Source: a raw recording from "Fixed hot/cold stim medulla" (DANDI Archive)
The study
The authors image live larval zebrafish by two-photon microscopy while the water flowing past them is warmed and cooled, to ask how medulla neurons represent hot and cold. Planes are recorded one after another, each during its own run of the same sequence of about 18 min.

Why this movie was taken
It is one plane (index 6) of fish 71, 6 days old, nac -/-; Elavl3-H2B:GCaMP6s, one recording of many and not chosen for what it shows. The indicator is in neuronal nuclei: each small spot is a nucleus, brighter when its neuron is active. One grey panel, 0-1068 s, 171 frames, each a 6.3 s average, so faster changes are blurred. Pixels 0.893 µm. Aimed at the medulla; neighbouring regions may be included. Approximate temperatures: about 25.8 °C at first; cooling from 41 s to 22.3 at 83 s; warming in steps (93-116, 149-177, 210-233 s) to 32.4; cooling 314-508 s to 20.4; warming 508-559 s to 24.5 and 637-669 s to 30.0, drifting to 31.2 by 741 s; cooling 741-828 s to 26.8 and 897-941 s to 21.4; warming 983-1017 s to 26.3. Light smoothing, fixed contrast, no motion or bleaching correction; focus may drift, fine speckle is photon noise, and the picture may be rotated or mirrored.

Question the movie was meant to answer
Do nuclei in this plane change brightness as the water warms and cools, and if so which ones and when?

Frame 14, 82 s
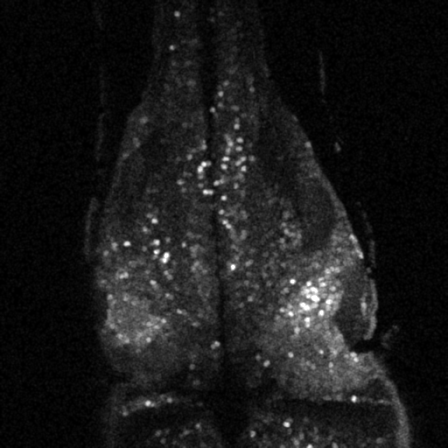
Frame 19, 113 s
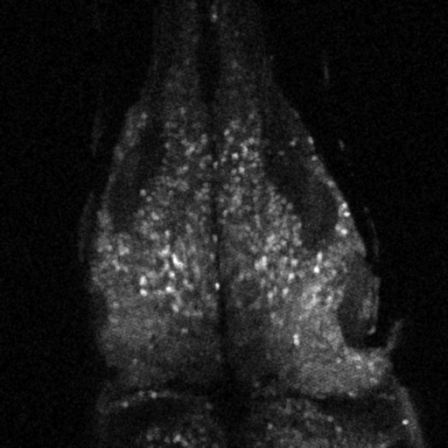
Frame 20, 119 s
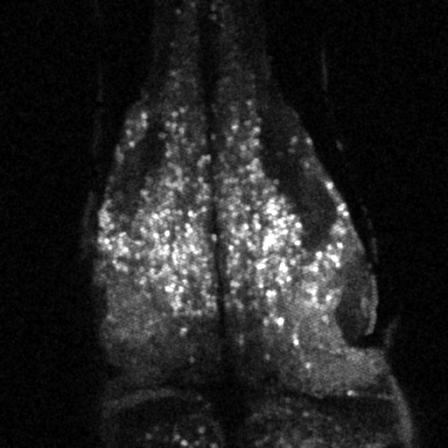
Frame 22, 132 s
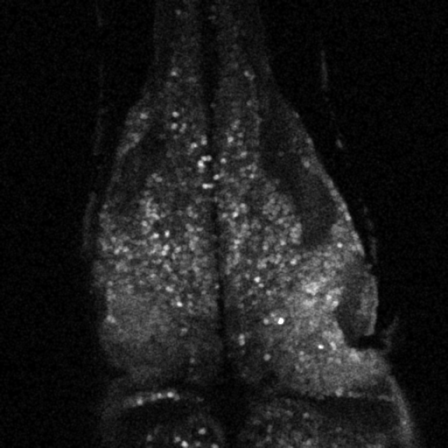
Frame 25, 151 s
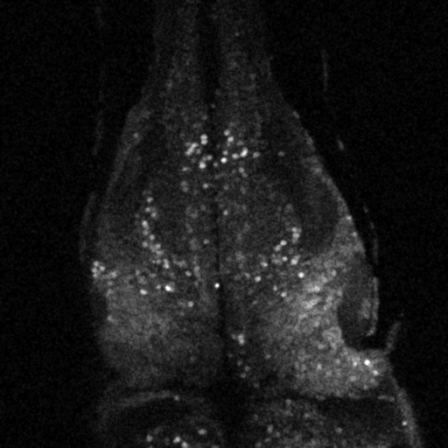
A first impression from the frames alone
Rostrolateral neurons fire only when water is cool and also falling in temperature, and stop at the first warming. Frames show the cluster bright at 82-88 s, 377-515 s and 886-980 s, and fading near 94-101, 515-528 and 986-993 s, soon after warming starts. It is weak in the fast fall from 31 to 27 °C (760-823 s) and quiet at steady 25 °C (132-151 s), yet stays bright while cold water only drifts down (942-980 s). Neither level nor rate alone fits. It is still dim at 270-364 and 760-792 s, when the caudal arc group rather than the midline spot is in view, so the focal state marked by that arc does not by itself light it. Inference: the cells combine falling temperature with a cool range, or cool drive is vetoed by warming. If they are granule cells, mossy fibres would be delivering an already gated thermal signal.

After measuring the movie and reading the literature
Hindbrain cold cells adapt, then silence on rewarming
A compact patch of neurons on each side of the front hindbrain of a larval zebrafish lights up as the water cools below about 26 °C and fades to half within 9-24 seconds of rewarming, while the water is still cold, as expected of cold-sensing cells that compare the present temperature with that of the past minute.

What could not be tested comes first: no marker or atlas identifies these cells, depth was not measured, behaviour is unavailable, and no recording gives small warm steps within steady cold. 'Granule cells' and 'gated mossy-fibre signal' therefore remain untested.

On each side of the rostral hindbrain lies a compact group of nuclei that brightens when water cools. In the main movie 42 of 59 nuclei follow the cold periods. The reader saw the pattern correctly: activity in all three cold episodes, little when water falls from 31 to 27 °C, silence at 25 °C reached by warming yet activity at 25 °C reached by cooling (0.04 versus 0.63 at 23.5-25 °C). At 12 of 12 long-cold offsets in six movies, activity halved 9-24 s after warming began, at 20-24 °C. The patch is clear in all four planes of fish 71, two of them nearly the same section, and weaker in two other fish whose anatomy matches only roughly. It is bilateral and graded, and one burst at 119 s breaks the 'only when cooling' rule.

The reader proposed a cool range combined with falling temperature, or a warming veto. Adaptation fits better: activity depends on how far water is below a running average of about the last minute, through a threshold. With parameters chosen on five movies and scored on the sixth, adaptation gives r² 0.84-0.93 and the veto 0.71-0.89, adaptation ahead in 6 of 6 movies and in 177 of 222 nuclei. These nuclei are partly repeated between planes, 80 prefer some other model, and adaptation had the larger parameter search. A separate test is a steady 18.2 °C in fish 95: activity fell to 0.35 of its start in 80 s without warming, close to the predicted 0.32 and in 8 of 11 nuclei. A second, shorter hold went less well, keeping 0.85 where 0.60 was predicted. Hence 75%, not more.

Focus shifts with warming, but patches in planes 1, 2, 3 and 6 all darken, and displacement adds 0.01 or less once history is modelled. A thermometer 15-20 s late would fit nearly as well in some planes, but the cells dim only after recorded warming begins, and the tissue begins to move at the same moment. Frame averaging blurs latency by about 6 s and cannot produce the direction effect.

The nearest paper opened, PMC10310322, describes zebrafish cold-excited hindbrain neurons and slow cooling neurons; mouse cortex encodes cooling relative to adapted temperature (PMC9946826). The source paper was not found. What remains new is local: a bilateral rostrolateral patch with minute-scale adaptation, shared in part with medulla cold cells. It is a repeatable observation with a largely ordinary explanation.

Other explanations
1. Warming veto or cool-level x falling-rate conjunction (reader's view; about 15%, alone or added). For: offset 9-24 s after warming onset in 12/12; veto fits well (0.71-0.89 held out) and nearly ties adaptation in p3 (0.89 vs 0.91), and beats it in 15 of 42 p2 nuclei. Against: loses in 6/6 movies held out and in 177/222 nuclei; cannot explain decline at constant cold; adding a veto to adaptation lowers the fit. The decisive test, small warm steps within steady cold, is not in the data.
2. Focus leaves the cells at warming (contributes; about 5% as whole cause). For: tissue slides 3-6 px and the section visibly changes at warming; plane-2 frames shift in resemblance toward planes 3 and 6; y shift raises the level-only fit by 0.07-0.18. Against: cold cells fill the patch in planes 1, 2, 3 and 6 and all darken, p1 left barely responding; y shift adds 0.01 or less to adaptation; fish 95's decline at constant cold came with little shift. Depth itself could not be measured, and y shift is only a proxy.
3. Thermometer late by 15-20 s (about 5%). For: that lead fits well (0.73-0.92 held out; best of five in 26/222 nuclei). Against: cells fall only after recorded warming begins; tissue displacement turns within about one frame of it; the 81 s peak meets the recorded minimum. A few seconds are not excluded.
4. Indicator decay, bleaching, GCaMP temperature dependence: slow decay would prolong activity on warming; response recurs three times; warm-active nuclei do otherwise.
5. Swimming or arousal: bursts add transients (119, 924 s) but not 80-100 s plateaus; behaviour unavailable, so untested.

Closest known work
Nearest: PMC10310322 (MINE, eLife 2023; opened): larval zebrafish with temperature stimuli; neurons excited by colder temperature (cluster 12, mainly hind- and midbrain) and by cooling over slow timescales (cluster 4, enriched in forebrain); it warns its 10-s history may be too short. Left as new: in the passages read, no compact bilateral rostrolateral hindbrain patch, minute-scale adaptation or early offset on rewarming.
PMC9946826 (mouse cortex, 2023; opened): cooling encoded relative to adapted temperature; transient and sustained cool cells. Same principle; other species, region, timescale.
PMC4843090 (insect review; opened): cold receptors excited by cooling, inhibited by warming.
PMC12151342 (zebrafish thermal plaid; opened): matched passages concern behaviour and modelling.
PMC13121368 (CaMPARI2 zebrafish; opened): nothing relevant in matched passages.
PMC5985529 (2018 Neuron, identified from memory as the zebrafish heat circuit model): not in the collection, unread.
PMC10624821 (Drosophila ON responses): abstract only.
Established knowledge, unchecked here: vertebrate cold fibres fire more on cooling, adapt, and fall silent on warming.

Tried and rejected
Fixed sensor lead (good fit, contradicted by timing); cooling rate alone (R² 0.02-0.15); level alone (0.64-0.79); hard and graded warming veto, level x rate product, adaptation plus veto (all worse held out); y shift as focus covariate. Cerebellar identity could not be settled.

